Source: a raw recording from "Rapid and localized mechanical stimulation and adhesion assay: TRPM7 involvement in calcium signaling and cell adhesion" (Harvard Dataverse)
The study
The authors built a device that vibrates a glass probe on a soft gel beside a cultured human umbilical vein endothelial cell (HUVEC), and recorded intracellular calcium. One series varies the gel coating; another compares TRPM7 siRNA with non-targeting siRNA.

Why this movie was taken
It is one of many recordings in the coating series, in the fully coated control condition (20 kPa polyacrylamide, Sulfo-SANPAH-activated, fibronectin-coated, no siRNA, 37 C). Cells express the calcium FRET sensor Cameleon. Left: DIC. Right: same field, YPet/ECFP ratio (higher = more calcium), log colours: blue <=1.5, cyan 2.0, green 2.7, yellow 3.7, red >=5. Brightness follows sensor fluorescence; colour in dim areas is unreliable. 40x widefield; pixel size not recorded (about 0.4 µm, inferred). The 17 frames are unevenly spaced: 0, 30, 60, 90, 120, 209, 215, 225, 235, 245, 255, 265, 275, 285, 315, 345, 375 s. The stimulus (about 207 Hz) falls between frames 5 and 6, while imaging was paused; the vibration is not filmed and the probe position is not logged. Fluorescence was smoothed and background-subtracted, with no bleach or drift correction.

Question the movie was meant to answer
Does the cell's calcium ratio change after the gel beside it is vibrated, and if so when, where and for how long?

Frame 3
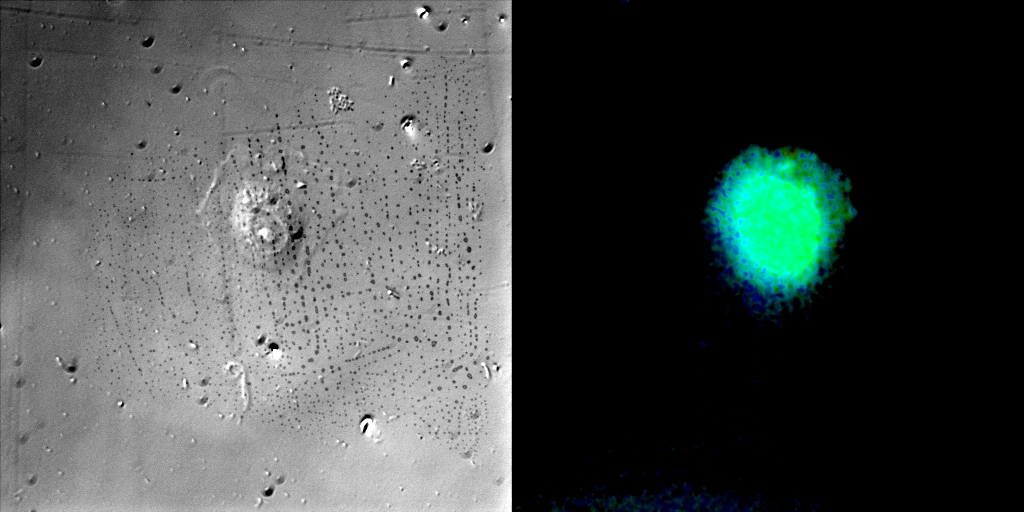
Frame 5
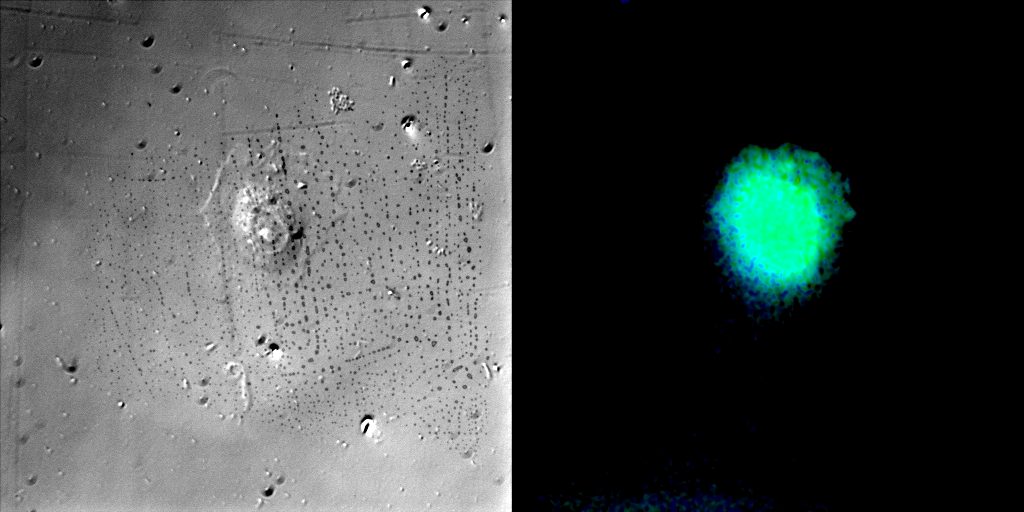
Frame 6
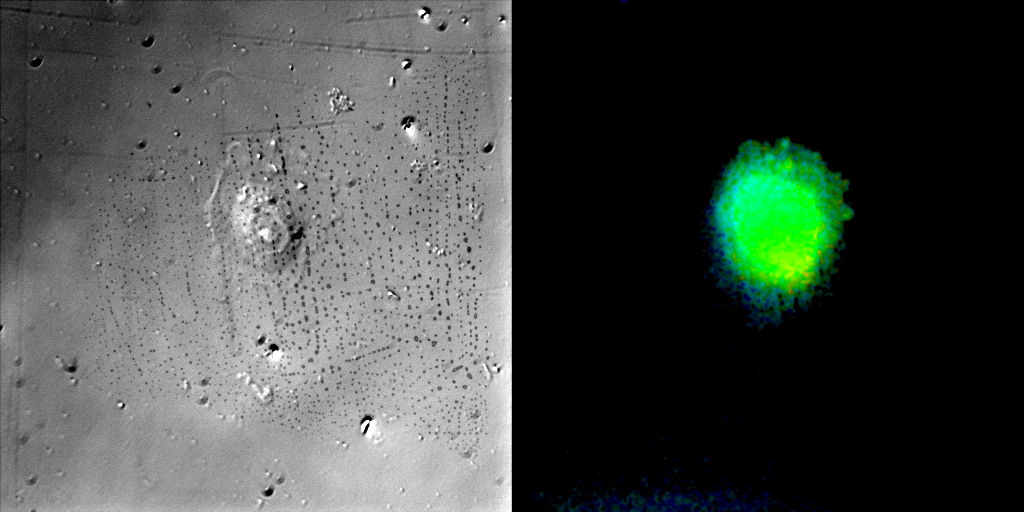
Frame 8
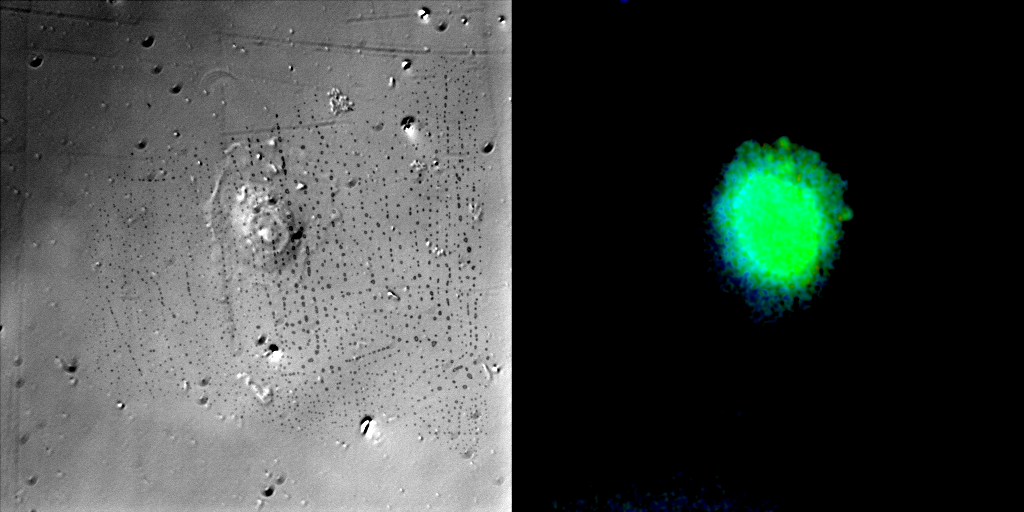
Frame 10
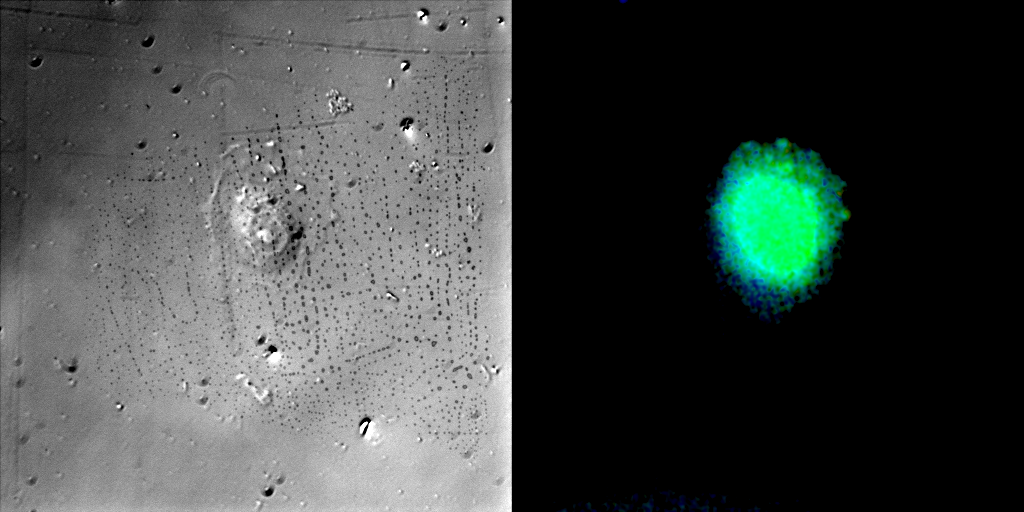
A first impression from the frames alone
Steep one-sided calcium rise that stays graded instead of flooding the cell. Seen: in the first sample after vibration the ratio is about 3 beyond the nucleus but only about 2.4 at the far end, against an even 2.24-2.28 before. No front crosses the cell afterwards; the high side simply falls. Established: earlier work with this kind of device reports mostly global rises, and mainly local ones when PLC is blocked or the ER is depleted. Inference: local entry without strong IP3-driven amplification would look like this in an untreated control cell, which would matter for how coating or TRPM7 effects are scored. A larger event caught while fading remains possible.

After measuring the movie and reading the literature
Calcium rises near the probe and fades with distance
After the gel was shaken, one end of this blood-vessel cell showed a calcium rise about three times larger than the other end, fading within half a minute; this matches the near-the-probe response the authors already describe as usual, although the onset was not filmed.

What cannot be tested comes first: the vibration and onset were not filmed, the probe is not logged, and separate YPet and ECFP signals cannot be recovered. The cause is therefore inferred.

What is seen in this one cell is clear. The ratio was flat before stimulation (2.2-2.3). In the first frame afterwards it ran from 2.39 at the top to 3.06 at the bottom, and the gradient shrank over the next 26 s. The near third rose 32%, the far third 10%; both were highest in that first frame, so no front crossed on film. The near end fell while the far end stayed level for 16 s. A small even elevation of about 5% remained.

Processing could not easily have made this. Smoothing of 1.5 px is far finer than the 75 px fall-off. The near side exceeds the far side at matched brightness in all five bands, though less in the dimmest, and every side of the rim rises, which a channel shift would not give. DIC drift is negligible. Sparse sampling is the real weakness, because an earlier event may be missed.

A clear local rise repeats in 2 of 5 other movies, one fully coated and one low-fibronectin. In the latter the near side is still rising between its first two frames while the far side stays at baseline. Two of five are whole-cell floods and the uncoated cell is marginal.

A fading flood remains possible. One of the two floods became uneven as it faded, with far/near down to 0.15 and a spread of values like that seen here. The difference lies in timing and form: that unevenness appeared about 40 s or more after imaging resumed, with a falling far side and a smaller near-far difference. I put a local response at about 75% and a fading larger event at about 17%.

Whether calcium came through mechanosensitive channels or nearby stores, and whether IP3 amplification was weak, is untested.

The pattern is not new. The source paper describes a rise near the probe with weaker response farther away in most cases, and scores a region close to the probe. The group's 2011 paper defined local and global responses, with 20% local in untreated controls and mostly local responses after ER depletion or PLC block. By that rule this cell is local at frames 6-7 and at the borderline (0.51-0.54) by frame 8, so scoring depends on early frames. What is left is a fall-off length for one cell, and a 2-to-2 split among four coated cells that is too small to interpret.

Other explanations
1. Fading, unfilmed larger event: about 17%, raised after a further test. For: in 1 of 2 sibling floods (0430 C1) the fading cell becomes clearly uneven, far/near 0.58, 0.55, 0.33, 0.15 at 275-305 s, with pixels from 1.09 to 1.39 at a mean log rise of 0.206, a spread like frame 6 here (1.05 to 1.42 at 0.168). This undercuts far/near ratio as proof. Against: at similar mean rise the near-far difference is 0.133 there and 0.036 in the other flood (0423 C1, far/near 0.87) versus 0.232 here; there the far third is falling (0.374, 0.164, 0.060 at 10 s steps), here it is level (0.096, 0.094, 0.063 over 16 s); the unevenness there appears about 40-70 s after imaging resumed, and both floods were still saturating or near-saturating for 12-15 s, whereas here the gradient is in the first frame. The paper says imaging resumed immediately, but the exact delay is not logged.
2. Localised store release near the probe rather than entry: about 35% as the source of a local rise; not distinguishable here.
3. Thickness, focus, bleaching, registration, background subtraction or display artefact: about 4%. Brightness-matched and azimuth tests argue against it; raw channels are missing.
4. Spontaneous local event in the pause: about 4%. None in the five baseline frames.

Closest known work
Nearest: PMC4422584 (opened, passages; source). Same cells, device and pattern, described as the usual response. Left over here: a fall-off length and far/near number for one cell.
PMC3203865 (opened, passages): HUVEC, Cameleon, horizontal gel vibration with the probe 13 um from the cell. Controls 80% global, 20% local (Fig 2B, Video S6 by caption); local means the far-third rise is under half the near-third rise. Majority local with thapsigargin, U73122, gadolinium or ML-7. This cell is local by that rule at frames 6 and 7. Differs: probe geometry, and a modest far rise here.
PMC4300085 (search opening only): model of abortive and propagating calcium waves.
PMC4337650 (search opening only): force-evoked ER and plasma-membrane calcium signals in stem cells; different cell and stimulus.

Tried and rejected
Far/near ratio as sole proof of locality: rejected, because a fading sibling flood falls to 0.15-0.58.
My earlier use of whole-cell linear slope to dismiss a fading flood: weakened, because those cells are about three times larger in area (about 37,000-40,000 v 12,600 px) and the fading pattern is not linear; thirds, spread and timing are now used instead.
Residual gel displacement as a marker of the probe: no coherent field (0.11 px for 5->6, below 0.16 px for 4->5).
Brightness as a stand-in for raw channels: saturated core, noisy rim.
A delayed far-end peak: none.
Artefact of dim pixels, background or channel shift: not supported.
The measure is neither blind nor always positive: it finds two floods and only a marginal rise in the uncoated cell.

